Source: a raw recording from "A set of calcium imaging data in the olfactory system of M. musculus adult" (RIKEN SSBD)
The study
In vivo two-photon GCaMP imaging of the adult mouse olfactory system, from sensory neurons to mitral/tufted cells, comparing activity during nasal airflow and during odors at several dilutions.

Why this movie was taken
It is one of many odor trials, not chosen for what it shows. A tracheotomized mouse expresses GCaMP3 (brighter when calcium rises) in mitral/tufted cells; the imaged parts are inferred to be dendrites in glomeruli. Odor: guaiacol 1:1000 (inferred from the file label) for 12 s; onset near 55 s is inferred from sampled trials of the series, not recorded. Artificial sniffing, about one cycle per 0.6 s (inferred). Both panels show the same 410 x 24 µm strip (0.66 µm per pixel). Top: gray fluorescence. Bottom: dF/F against 48-53 s, blurred: black no change, red +30%, yellow +80%, white +150% or more, blue -25%, cyan -50%. Detector offset is not subtracted. 268 frames, 0.104 s apart, each the mean of 3 scans, cover 48.0-75.8 s of an 81 s recording. No motion or bleaching correction, so drift can mimic signal change.

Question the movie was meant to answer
Does fluorescence in the strip change with sniff cycles or around the odor period, and if so where, when and in which direction?

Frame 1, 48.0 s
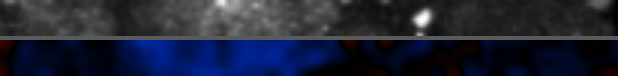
Mitral and tufted cells, the output neurons of the olfactory bulb, carry the GCaMP3 here, and the granular patches of neuropil are probably their dendritic tufts inside glomeruli. In each glomerulus, sensory axons expressing one odorant receptor release glutamate onto those tufts, while periglomerular and short-axon cells shape the input with inhibition. A principal cell can therefore be excited or suppressed by an odor. Airflow alone can also drive sensory neurons, partly through their mechanical sensitivity, so tuft calcium may rise and fall with each artificial sniff before any odor arrives. Guaiacol, expected near 55 s, will test whether odor input adds to, reshapes or suppresses that rhythm.

The tissue is now in its pre-odor state. The broad, brightest neuropil region, wide enough to hold one large glomerulus or two neighbors, sits modestly below its own 48-53 s mean, by less than about 25%, while the dim neuropil beyond the dark gap is close to its mean. So calcium in the broad region is probably not steady at rest; this may be the trough of a sniff cycle, though one frame cannot exclude drift. The compact, very bright body in the gap, perhaps a soma heavily filled with indicator, shows little deviation.

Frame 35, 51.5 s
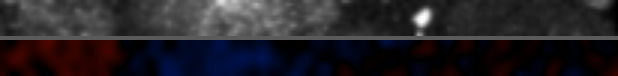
The tufts are still in their pre-odor state, and those of the broad region are already following the artificial sniffs. Their calcium rises and falls on every cycle, from about 10-14% below the 48-53 s mean to 10-15% above it, with peaks near 48.3, 48.9, 49.5, 50.1, 50.7 and 51.3 s. The spacing of 0.6 s matches the sniff cycle, so each clean-air sniff probably drives a pulse of input here. In other mice, airflow-evoked responses appear in about half of all glomeruli and vary in strength between them, consistent with receptor-specific mechanosensitivity (PMC13116878). Ambient odor could add to it.

The separate patch and the dim neuropil beyond the gap barely share the rhythm: their sniff-locked swing is only about 2%, and it comes roughly 0.1 s later. The patch also creeps slowly from about 3% below its mean to 5% above, and both show a weak, brief rise near 50.8 s. Such a bounded difference fits glomeruli with different airflow sensitivity. The gap and bright body swing by only about 1% or less while the broad region swings by about 12%, so whole-field brightness or lateral shift cannot explain the rhythm, although some local focus change remains possible.

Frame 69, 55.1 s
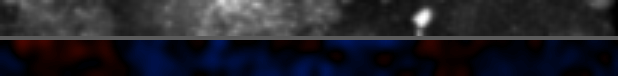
The broad region's tufts keep pulsing with each sniff, and no guaiacol response has appeared. Their calcium peaks about every 0.6 s, near 52.0, 52.5, 53.1, 53.7, 54.4 and 54.9 s, at roughly 7-12% above the mean, and sinks between peaks to 11-16% below. The swings are of similar size from sniff to sniff, as expected if clean air delivers a steady input to airflow-sensitive sensory neurons, and they show no sign of a slow trend large enough to resemble an odor response.

The tufts beyond the gap show a separate kind of activity: from 53.1 to 53.5 s their calcium rises weakly, by at most about 8%, across the whole width and then returns. It does not recur with each sniff, so it probably reflects a brief, spontaneous input shared by the tufts of one glomerulus. The separate patch stays within about 5% of its mean. If odor onset is near 55 s, too little time has passed for delivery, receptor transduction and GCaMP3's rise, so the absent response says nothing yet about tuning.

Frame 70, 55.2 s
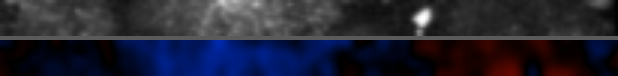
The broad region's tufts enter another trough of their airflow rhythm: calcium is about 11% below the mean in the core and 8% below in the flank nearest the separate patch. This comes on schedule, about 0.6 s after the trough at 54.7 s, and is no deeper than earlier ones, so it needs no odor-evoked inhibition. The descent began at 55.0 s and is therefore spread over about 0.3 s, the same slope as on previous sniffs and not too fast for clearing calcium and a relaxing indicator.

The dim neuropil beyond the gap rises weakly, by about 4% across its width, while the separate patch is about 2% below its mean. This rise is smaller than the spontaneous one at 53.3 s, so by itself it could be ongoing activity or the first trace of guaiacol; only the next frames could tell. The opposite directions do not require a focus shift, since these glomeruli were already pulsing independently.

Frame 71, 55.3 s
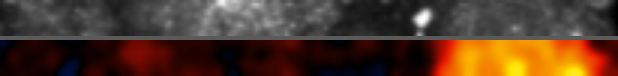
Mitral/tufted dendrites in the previously dim neuropil beyond the gap are now strongly excited. GCaMP3 rises within about 0.1 s from near baseline to roughly 60% above it, and the tuft texture brightens in the raw fluorescence too. The rise spans almost the whole patch and stops sharply beside the bright body, as expected if one glomerulus's sensory axons release glutamate onto its tufts together, with the principal cells firing a synchronized burst. Its timing suits the first guaiacol-laden sniff, although onset is only inferred and one frame cannot show persistence.

The broad region climbs from its trough to about 4-11% above its mean, which is the ordinary upstroke of its airflow rhythm. The excitation beyond the gap therefore starts on that same upstroke, as expected if one inhalation brings both air and odor to the sensory neurons. The separate patch stays near baseline. The bright body keeps its place, making drift an unlikely cause of so large and bounded a rise. The weak rise here at 55.2 s, which I could not assign, may have been the start of this response.

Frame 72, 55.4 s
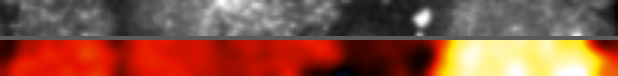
Excitation has now reached all three neuropil regions, but with different strength and timing. Tufts beyond the gap climb further, to about 125% above baseline. The separate patch, at its mean 0.1 s ago, jumps to about 30%, and the broad region goes from 4-11% to roughly 20-30%. Part of the broad region's climb is its ordinary airflow pulse, but clean-air sniffs never carried it beyond about 15%, so odor input has probably been added. The narrow seam between the two rises less, and the gap only by about 8%, so the increase follows the neuropil and is unlikely to be uniform brightening or drift.

The tufts beyond the gap probably receive the more sensitive receptor input: stronger drive brings their mitral/tufted cells to firing sooner, and GCaMP3 crosses a visible level earlier. The separate patch, which hardly followed clean air, gives the cleaner comparison and is about one frame later. Its receptors may be less sensitive, or local inhibition may hold it back. Repetition over later sniffs is needed.

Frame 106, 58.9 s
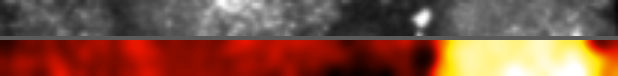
Guaiacol now drives a sustained response on which every sniff writes its own pulse, about 0.6 s apart, in all three regions. Tufts beyond the gap pass the top of the scale, 150%, from 55.6 s; the raw fluorescence suggests about 200% near 56.0-56.7 s, on the second and third odor sniffs. From 57 s their troughs deepen, to about 145%, 133%, 117% and 103%, while the peaks still reach about 150% at 58.4 s. This persistence over six sniffs supports odor input.

The broad region and separate patch peak at 56.1 s, at about 50% and 78%. Later sniffs still lift the broad core to about 40% and the patch to about 45%, so neither loses most of its response: the values of 10-20% reached between are sniff troughs. The patch had only a 2% rhythm in clean air and now swings by nearly 30% on each sniff, so this pulsing is odor-driven. Its early overshoot and the slow loss elsewhere could come from sensory-neuron adaptation, presynaptic inhibition or periglomerular inhibition. The bright body's small, slow rise is probably light spilling from the tufts.

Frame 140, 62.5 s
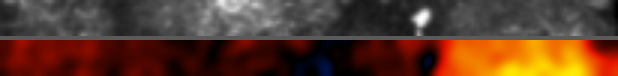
The guaiacol response keeps pulsing with every sniff, and its decline now differs between glomeruli. Beyond the gap, peaks fall steadily from about 146% at 59.1 s to 113% at 62.1 s, and the troughs between them from about 103% to 61%. The broad core's peaks slip from 37% to 25% and its troughs from 10% to about 2%. The separate patch does not decline: its peaks stay at 40-45% and its troughs near 13-19% across all six sniffs. The low values at 62.5 s are one more trough.

All three receive the same sniffs, so falling odor delivery alone would not spare one. Sensory-neuron adaptation, transmitter depression or presynaptic inhibition could differ with receptor type and drive; imaging of glutamate in other mice shows that input to different glomeruli can adapt, hold or grow over repeated inhalations of one odor (PMC8059884). The size of each swing is nearly unchanged in the broad region, so there it is mainly the level underneath the pulses that sinks. The bright body stays in place to within about a micrometer, arguing against lateral drift.

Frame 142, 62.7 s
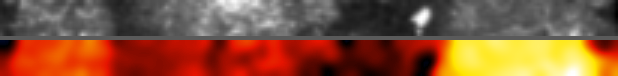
The tufts in all three neuropil regions take in a fresh burst of excitation, the input of one new sniff. Beyond the gap, GCaMP3 climbs from about 60% to 93% and then 102% above baseline. The separate patch climbs from 13% to 27% and then 42%, and the broad core from about 6% to 24%. The flank of the broad region nearest the patch is ahead of the rest: it has already left its trough at 62.5 s, when the others are still at or near theirs, and reaches its 19% peak one frame later. Strength and timing therefore do not simply go together, since this weakly driven flank starts first, the strongly driven glomerulus follows and the patch comes last. Receptor sensitivity, the time at which air and odor reach each receptor zone, and local inhibition could all set this order.

The weaker glomeruli remain excitable, so adaptation or inhibition has not silenced them. Airflow can supply much of the broad region's pulse, which is no larger than before the odor, but not the patch's, which hardly responded to clean air. The gap and bright body change little, arguing against uniform brightening.

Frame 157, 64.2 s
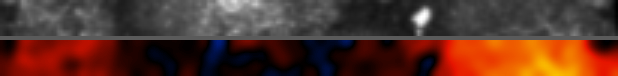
The tufts continue to follow the sniffs, as they have throughout the odor, with low points near 63.0, 63.6 and 64.2 s. Each cycle brings a pulse of sensory input, and GCaMP3 only partly recovers before the next one. Beyond the gap, the signal swings between peaks of about 100% and 95% and troughs of 61%, 55% and 49%. The broad region peaks at about 15-23% and returns to baseline at its troughs, so each pulse is now little more than its clean-air pulse riding on a nearly normal level.

The separate patch still swings between about 18% and 45-48%, without decline. Clean air moved it by only about 2%, so airflow alone is unlikely to sustain it; guaiacol input must persist here while the drive beyond the gap weakens. The order within each cycle also repeats: the flank nearest the patch peaks first, the tufts beyond the gap and the broad core follow almost together, and the patch is last by roughly 0.05 s. The flank's separate timing favors two neighboring glomeruli within the broad region. The bright body changes by only about 1-2% per sniff.

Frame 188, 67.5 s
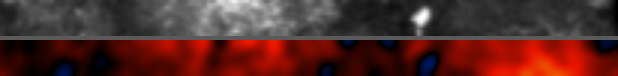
Guaiacol drive to two of the regions collapses, probably because the odor pulse has ended. Until 66.9 s every sniff still evokes a pulse: beyond the gap, peaks slip only from about 93% to 82% and troughs from 48% to 41%, and the separate patch keeps peaks of about 40-45%. The next sniff brings no pulse to either one. By 67.5 s the tufts beyond the gap have fallen to about 25%, below all earlier troughs since onset, and the patch to near baseline. Response onset at 55.3 s plus 12 s gives 67.3 s, which fits odor end closely.

The broad region does not lose its pulse. Its rhythm has continued throughout, with peaks of 10-17% and troughs sinking to about 10% below baseline, and the same sniff that fails to excite its neighbors lifts it to about 17%. Airflow alone can explain this, since clean air drove a pulse of the same kind before the odor. The peak is somewhat higher than the two before it, about 10%, so a brief release from odor-evoked inhibition is possible but not shown. Thus the odor-driven glomeruli fall silent together while the airflow-driven one keeps time.

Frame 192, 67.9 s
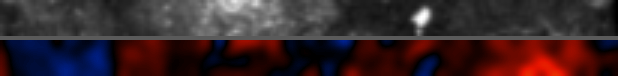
The broad region's tufts complete an ordinary sniff cycle now that the odor has probably ended: GCaMP3 falls from about 13-17% above baseline to roughly 6-7% below by 67.8 s, then turns up at 67.9 s, again first in the flank nearest the separate patch. Clean air before the odor drove pulses of the same duration and similar size, so airflow is the simplest source, although leftover odor is possible. The fall takes about 0.3 s, as on earlier cycles, and needs no focus shift.

The other regions do not join in. Tufts beyond the gap decline frame by frame to about 14% above baseline, as expected if guaiacol input has ended and calcium and the indicator are relaxing. The separate patch sinks to about 7% below its baseline, lower than it sampled on most pre-odor frames. It may be mildly suppressed by adapted receptor input or by inhibition that outlasts the odor, but one cycle cannot tell a lasting change from a dip.

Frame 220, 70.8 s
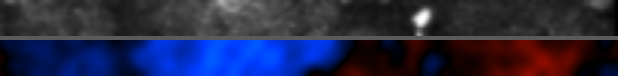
The broad region's tufts sink below their pre-odor calcium level over about two seconds while still pulsing with each sniff. In the core, successive peaks step down from about 11% above baseline at 68.0 s to 1%, then 9%, 13% and 16% below, and the troughs from 10% to 25% below. The swing also shrinks to less than half its pre-odor size. The flank nearest the separate patch changes less: its troughs reach 16% below, but its peaks return to baseline and its swing stays fairly large. The fall and the loss of pulse size together suggest weaker airflow-driven input to the core, from adapted sensory neurons, presynaptic inhibition of their terminals or inhibition of the tufts. In other work, suppressed mitral/tufted calcium nearly always came with reduced glutamate input (PMC8059884), which favors the first two.

The tufts beyond the gap do something new. After their guaiacol response has relaxed, small pulses appear on each sniff from 68.6 s, rising to about 16-20% and falling to 8-11% between. Clean air moved these tufts by under 2% before the odor. The separate patch stays about 5-10% below baseline. The core's fall is too abrupt and local for bleaching, but a slow focus change could add to it.

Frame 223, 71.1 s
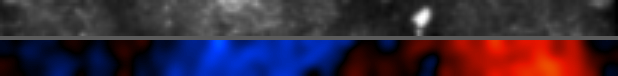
The tufts beyond the gap receive another sniff pulse, the largest since the odor ended. Their GCaMP3 signal stays near 8% above baseline through 70.9 s, then climbs in two successive frames to about 26%, and over 35% in the brightest tufts. The rise is nearly equal across the patch, about 7-10 points in its first frame, so the tufts are driven together; the part that looks brighter was simply still higher beforehand. The pulse exceeds the pre-odor rises here, which reached at most about 8%, so residual guaiacol may be boosting it, or the odor may have left this glomerulus more responsive to airflow.

The broad region joins the same sniff, but earlier and from a lowered level. Its flank nearest the separate patch recovers from about 16% below baseline at 70.8 s to baseline at 71.0 s and is already falling again, while the core rises only from 25% to 18% below. Suppression there thus reduces the pulse without abolishing it, consistent with glomerulus-specific inhibition or adapted input. The bright body stays fixed, arguing against lateral drift.

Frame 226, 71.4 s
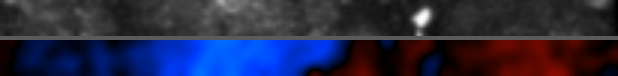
The pulse in the tufts beyond the gap ends within the same sniff, and their calcium relaxes over about 0.3 s. GCaMP3 falls in each successive frame from about 26% above baseline to 20%, 14% and 9%, steadily enough to suit calcium clearance and indicator decay without fresh input. Whatever drove the pulse, residual guaiacol or airflow, did not sustain it.

The broad region's tufts sink over the same frames, from about 18% to 27% below baseline in the core, and near 30% in its deepest part, while the flank nearest the separate patch loses its recovery and returns to 15% below. The separate patch slips only from about 4% to 6% below. A shared sniff trough contributes to all three declines, but only the broad region's core goes this far below its pre-odor level. That supports post-odor suppression of its airflow-driven input, through adapted sensory neurons or local inhibition, though it does not separate the two. The bright body remains fixed and steady, so lateral drift is unlikely; a small focus shift could still deepen the dip.

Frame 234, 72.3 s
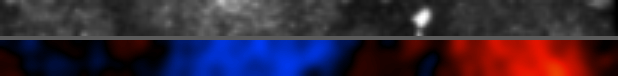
The tufts beyond the gap continue with one pulse per sniff: a smaller one peaks near 71.7 s at about 17% above baseline, fades to 7% by 72.1 s, and a stronger one reaches roughly 23%, and about 30% in the brightest tufts, by 72.3 s. Each sniff probably still delivers a pulse of sensory input, from airflow or lingering guaiacol; their uneven size suggests variable responses from sniff to sniff.

The broad region keeps the rhythm too, but from a lowered level. Its flank nearest the separate patch nearly regains baseline at 71.6 s, sinks to about 17% below by 71.9 s and is back within 2% by 72.2 s, about 0.1 s ahead of the tufts beyond the gap, while its core only swings between about 18% and 27% below baseline. Before the odor, flank and core rose almost together and by similar amounts; now the flank keeps most of its pulse and the core less than half. That difference favors two glomeruli here, of which one is more suppressed. The different timing argues against uniform brightening, though sniff-locked focus shifts could contribute a little.

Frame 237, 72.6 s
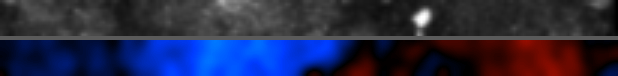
The tufts in all three neuropil regions relax together into another sniff trough, roughly 0.6 s after the last, as expected when sensory input pauses between inhalations and calcium is cleared. The broad region leads: its flank nearest the separate patch falls from about 2% below baseline at 72.3 s in each successive frame, to 18% below, while its core deepens from 19% to 28% below. Tufts beyond the gap hold their peak of about 22% through 72.4 s and only then drop, to about 9% above baseline. This repeats the order seen on the previous cycle, supporting a real difference in timing between glomeruli, perhaps set by receptor input and local inhibition.

The core's trough is as deep as at 71.4 s, so its post-odor suppression shows no clear recovery yet. The separate patch touches baseline at 72.4 s and slips to about 7% below. The bright body stays fixed and steady, arguing against lateral drift, though a sniff-locked focus shift could exaggerate the shared fall.

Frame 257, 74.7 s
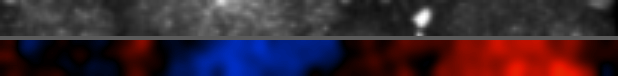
The tufts keep following the sniff rhythm on every cycle, and the broad region's post-odor suppression is at most slightly relieved. Beyond the gap, GCaMP3 peaks at about 20-22% above baseline near 72.9, 73.5, 74.1 and 74.7 s and falls to about 5-7% between. These pulses show no decline, so airflow could be driving them, although lingering guaiacol remains possible.

The broad region's core peaks at about 18% below baseline at 72.9 s and 15% below at 74.1 and 74.7 s, but its troughs stay at 26-28% below. The pulses have grown a little while the level reached between sniffs has not risen, so the input delivered by each sniff may be recovering before the resting level does. The flank nearest the separate patch reaches baseline or slightly above on each of the last three pulses and leads the tufts beyond the gap each time. The separate patch returns to about baseline on the strongest pulses. The gap and bright body hardly follow the rhythm, so focus shifts are unlikely to explain these swings, though they may add to them.

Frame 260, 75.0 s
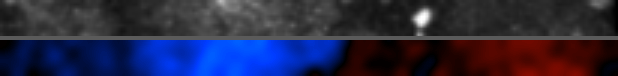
The tufts in all three regions sink together into another sniff trough, and its depth shows no recovery of the resting level in the broad region. That region's core falls in each successive frame, from about 15% below baseline to 26% below, and near 29% in its deepest part, much like the troughs at 71.4 and 72.6 s. The shallow level at 74.7 s was therefore the peak of a sniff pulse, and weakened receptor input or local inhibition probably still holds this region's calcium down.

The flank nearest the separate patch drops from slightly above baseline to about 17% below, and the patch slips to about 7% below. Tufts beyond the gap hold about 21-22% above baseline through 74.8 s, then relax to about 10%. The broad region leads again, as in the 72.6 s trough, supporting a repeatable timing difference between glomeruli. The bright body stays in place, and the flank's fall, spread over about 0.3 s, is no faster than its pulses before the odor, so calcium clearance can account for it.

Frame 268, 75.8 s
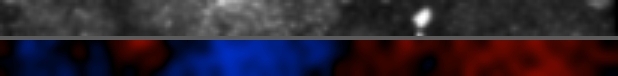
The tufts pass through one full sniff cycle and begin another, with the broad region still suppressed more than eight seconds after the inferred odor end. Its flank nearest the separate patch starts recovering at 75.1 s, while tufts beyond the gap are still at their trough. By 75.2-75.3 s the flank is just above baseline and the core has risen to about 11% below, its highest peak since the suppression set in, while tufts beyond the gap peak at only about 19% near 75.4 s. The flank falls first, and by 75.8 s it leads the next rise. The broad region thus leads on rise as well as fall, by roughly 0.05-0.1 s, probably because airflow input reaches it or its tufts sooner.

The core's new trough, about 26% below baseline, equals the last, so its pulses are growing but its resting level has not recovered. Pulses beyond the gap have not faded, which favors airflow over leftover guaiacol, even though these tufts barely followed clean air before the odor. The bright body and gap stay nearly constant, so focus shifts are unlikely to make up most of the swings.

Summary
Mitral/tufted cell dendrites receive glutamate from sensory axons in each glomerulus, and local inhibition shapes that drive. Before the odor, the broad region's tufts pulsed on every artificial sniff, about 12% either side of the mean each 0.6 s, while the separate patch and the tufts beyond the gap moved by only about 2%. At 55.3 s the tufts beyond the gap rose by about 60%, on the upstroke of that airflow rhythm; the patch and the broad region gained an odor response by 55.4 s. Beyond the gap the signal passed the 150% scale limit from 55.6 s, probably reaching about 200%, then declined to sniff peaks of 82% by 66.8 s. The broad core peaked at about 50% and sank to 10%, losing its raised level but not its pulses. The patch peaked at 78%, then held sniff peaks of 40-48% to the end. About 12 s after onset the patch and the tufts beyond the gap lost their pulses together. From 68 to 70 s the broad core sank to 15-28% below baseline with less than half its former swing, and remained low to 75.8 s, while tufts beyond the gap showed new pulses of about 15-25%. Adaptation, presynaptic inhibition and postsynaptic inhibition could each contribute; tuft calcium cannot separate them.

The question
Yes. Fluorescence follows the sniff period (0.60 s) throughout in the broad region, with a rhythm well above that at other frequencies and nearly absent from the gap and bright body. The patch and the tufts beyond the gap pulse strongly only with odor. The odor-period change is an increase in all three regions, from 55.3-55.4 s to about 67.3 s. Afterwards the broad core decreases by about 22% on average and its flank by 8%, the patch by 5%, and the tufts beyond the gap stay about 14% above baseline. Three other guaiacol trials of this field show the same pattern, including core decreases of 16-20%. They contain no odor-free control, and no sniff or valve record exists, so locking and guaiacol causation remain inferred. Percentages are underestimates because detector offset was not removed. Slow lateral drift stays within about a micrometer; focus change is constrained by the steady bright body but not excluded.

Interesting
1. Odor changes the timing within the broad region. Flank and core pulse almost together in clean air (flank earlier by about 8 ms), but the flank leads by about 43 ms during odor and 35 ms afterwards; the other three trials agree. They are probably two glomeruli, and odor may shift sniff phase separately in each. Sure of the relative shift, unsure of the cause, since a changed pulse shape could mimic it; test with a recorded sniff signal, faster imaging and several concentrations.

2. Post-odor suppression is local: the core loses level and more than half its pulse, while its flank keeps about three quarters. This could be adapted receptor input or glomerulus-specific inhibition. In other work, suppressed mitral/tufted calcium nearly always accompanied reduced glutamate (PMC8059884), and habituation after a 30 s odor reflected reduced peripheral input (PMC4585128), which favor the input side. Fairly sure it is local and repeatable, unsure of the site; test with blank trials, axon-terminal or glutamate imaging, GABA-B receptor block and a calcium-independent fluorophore.

3. Tufts beyond the gap follow clean-air-like sniffs about four times more strongly after guaiacol than before (swing about 7% against under 2%), without fading over eight seconds, in all four trials. Odor may linger, or it may leave the glomerulus more responsive to airflow. Moderately sure of the change, unsure of the cause; test by measuring odor clearance and imaging for a minute or more after the odor.

